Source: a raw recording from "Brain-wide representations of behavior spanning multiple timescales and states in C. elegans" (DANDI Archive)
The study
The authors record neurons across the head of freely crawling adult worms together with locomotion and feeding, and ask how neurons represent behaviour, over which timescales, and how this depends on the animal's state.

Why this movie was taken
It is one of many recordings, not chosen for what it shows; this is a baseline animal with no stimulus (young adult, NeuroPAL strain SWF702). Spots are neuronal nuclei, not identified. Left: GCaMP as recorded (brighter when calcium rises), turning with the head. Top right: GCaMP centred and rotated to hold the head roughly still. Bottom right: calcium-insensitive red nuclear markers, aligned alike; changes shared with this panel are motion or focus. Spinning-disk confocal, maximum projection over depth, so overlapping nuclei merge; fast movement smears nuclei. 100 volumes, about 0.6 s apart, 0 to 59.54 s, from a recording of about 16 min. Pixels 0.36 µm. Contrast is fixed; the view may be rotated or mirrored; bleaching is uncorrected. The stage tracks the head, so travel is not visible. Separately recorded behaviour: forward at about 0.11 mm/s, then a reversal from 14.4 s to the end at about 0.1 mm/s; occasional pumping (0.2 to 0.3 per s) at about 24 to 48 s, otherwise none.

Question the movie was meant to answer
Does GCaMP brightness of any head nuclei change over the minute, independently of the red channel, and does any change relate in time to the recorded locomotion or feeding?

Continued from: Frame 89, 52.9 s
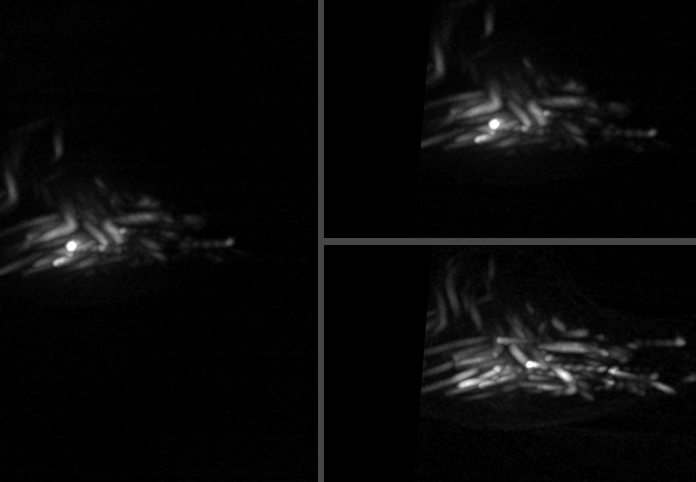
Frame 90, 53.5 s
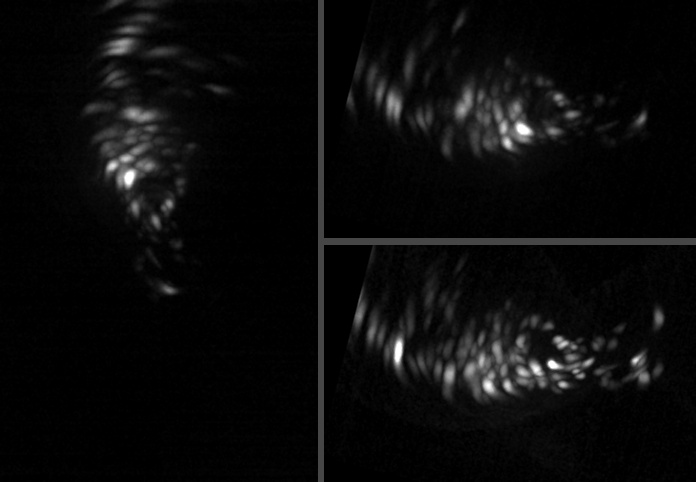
The worm keeps reversing through its dorsal neck bend, and its heading swings ventrally by roughly 80° in 0.6 s. Backing around a dorsal bend turns the head this way, but at 0.1 mm/s it would again need a very tight curve. The neck is already less sharply dorsal at 53.5 s, so unwinding of the bend, probably as dorsal muscle relaxes and ventral muscle shortens, likely adds to the turn. The nose does not yet tip clearly ventrally, as at 48.1 s, so no new ventral bend is evident at the front.

Slower motion at the front of the head lets its nuclei be compared again. The front ventral middle neuron remains brightest in GCaMP, with two companions still bright behind it and only moderate red there, so calcium looks sustained about 32 s after the group rose and more than 5 s after pumping ended. The dorsal front neuron does not stand out, again fitting its ventral-bend link.

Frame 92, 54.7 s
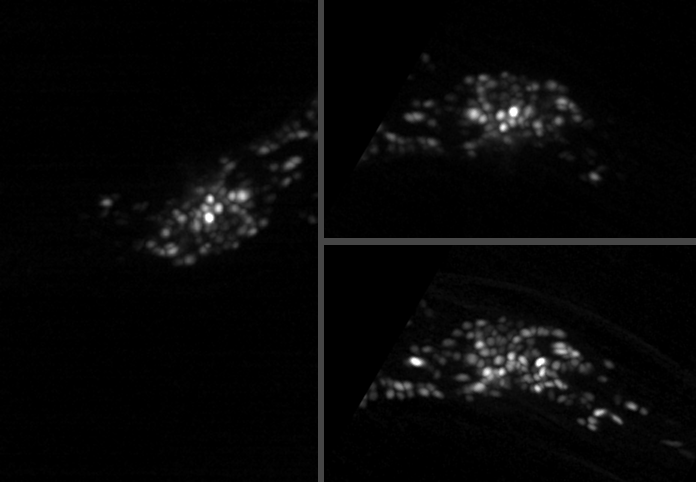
The worm begins another ventral bend at the front while still reversing. By 54.1 s the neck has nearly straightened and the nose already tips ventrally; by 54.7 s the nose curls further and the front of the head arches with it. Such ventral swings have recurred every 5 to 6 s since about 20 s, slower than the cycle of nearly 4 s during forward crawling. That regularity suggests rhythmic head bending coordinated with the backward wave rather than occasional steering. Nose and neck turn within about one volume of each other, so a separate lead by the head motor circuits cannot be claimed.

The heading swings ventrally by about 50 to 60°, then slows, and the ventral middle neurons resolve into one dominant front nucleus and two bright companions. Red there stays moderate, so calcium looks sustained about 33 s after the group rose. The rear pair is also distinct without a clear change. The dorsal front neuron is at most moderately bright and its area is bright in red, so its expected ventral-bend rise is not yet evident.

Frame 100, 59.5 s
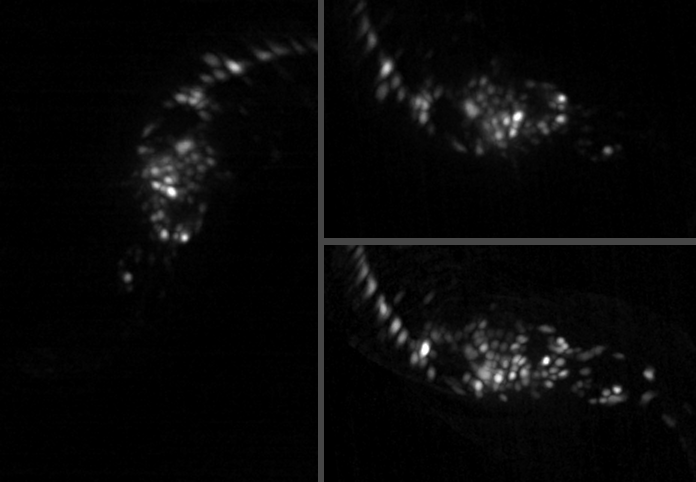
The worm keeps reversing through another full bend. Its ventral bend deepens through the neck by 55.3 to 56.5 s, and the heading turns well over 90° dorsally by 57.7 s. The neck straightens around 57.1 s while the nose is still curled, then bends deeply dorsal by 58.3 to 59.5 s. This neck-first dorsal bend again fits a backward-driving wave. Since about 23 s each ventral swing of the heading has exceeded the dorsal return, adding up to most of a full turn, so the worm is backing along an arc with its dorsal side inward.

The dorsal front neuron's delayed rise builds from 55.3 s, is clear by 56.5 s, and the cell is prominent in GCaMP through 58.3 s. At 59.5 s it is still bright, alongside a ventral front neighbour, although the neck is now strongly dorsal. The nose keeps its ventral bend until 58.3 s and some of it at 59.5 s, so the cell again fits the nose better than the neck. Slow decay could contribute, and the fairly bright red there adds uncertainty.

The front ventral middle neuron remains brightest, with companions, about 38 s after the group rose and 11 s after pumping ended. Its sustained calcium favours a reversal-related or slower state, but without the reversal's end these cannot be separated.

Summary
Head neurons exchange signals at the nerve ring and drive the muscles that bend the worm; nuclear GCaMP reports their calcium with a lag. Until about 14 s the worm crawled forward, bending every 3.6 to 4.2 s with the nose leading the neck. A dorsal rear neuron, a neighbour and a dorsal apex neuron gained calcium in the first 5 s. As reversal began, the dorsal rear cell fell by half within about 2 s, and none of the three showed a clear recovery; the apex cell had been declining already. A ventral middle group rose from about 18 s, reached roughly four times its level by 26 s, and stayed high through repeated bends to 59.5 s; its front member reached the display ceiling from about 29 s, so later growth cannot be read. A rear neuron followed from about 28 s, and a nose-tip nucleus nearly doubled. During reversal the bending cycle slowed to 5 to 6 s and the neck led the nose by about 0.5 s overall. A dorsal front neuron brightened with each ventral nose bend. The heading also drifted ventrally by most of a turn after 23 s, so the worm backed along an arc. Red nuclei showed no matching changes for the main cells where sharp, although red grew with the rear neuron's later brightening.

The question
Largely answered for locomotion. Several nuclei change GCaMP independently of red. The dorsal rear and dorsal front cells change within about 0.6 s of reversal onset, in opposite directions. The ventral middle group starts about 3 s after onset, well before pumping at about 24 s, and outlasts pumping by 11 s, so feeding neither starts nor maintains it directly. In another worm of the dataset, nuclei at the matching dorsal rear and apex positions also dimmed during both longer reversals, which supports a forward association. No change matched pumping. With one transition, no return to forward crawling, unidentified cells and overlap, no neuron's behavioural coding is established.

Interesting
1. The ventral middle group ramps up over several seconds and persists to the end, later than reversal neurons usually rise. It could sustain a long reversal or report a slower state. Confident in the time course, unsure of its role. Identify the cells by NeuroPAL, align many reversal starts and ends, and silence them during reversal.

2. The dorsal front neuron falls and stays low in forward crawling, rises at reversal, then rises with each ventral nose bend (peaks near 20, 27, 32.5, 38, 44 to 45, 50.5 and 56.5 to 58 s; correlation with nose bend about 0.7, its red about zero). It follows the nose better than the neck, and apparently only in reversal. RMED, a dorsal motor neuron, rises with dorsal bends (PMC4854516), so it fits poorly; SMDV also has dorsal cell bodies and drives ventral muscle, but that is a guess. Moderate confidence. Regress three-dimensional traces on nose and neck curvature separately, by direction.

3. In the first 5 s the dorsal rear and apex cells rise while the dorsal front and some ventral middle cells fall, the mirror image of 14 s. The worm may just have ended an earlier reversal, before the clip. Low to moderate confidence. Check the preceding minute of behaviour and calcium.

4. During reversal, dorsal bends clearly start at the neck (eight, from 18.6 s), but ventral bends appear at nose and neck almost together. A ventral set of the nose, also seen in two other worms, may explain this without a separate head rhythm. Moderate confidence in the pattern, low in the cause. Test with faster whole-body posture tracking and silencing SMD or RIV.

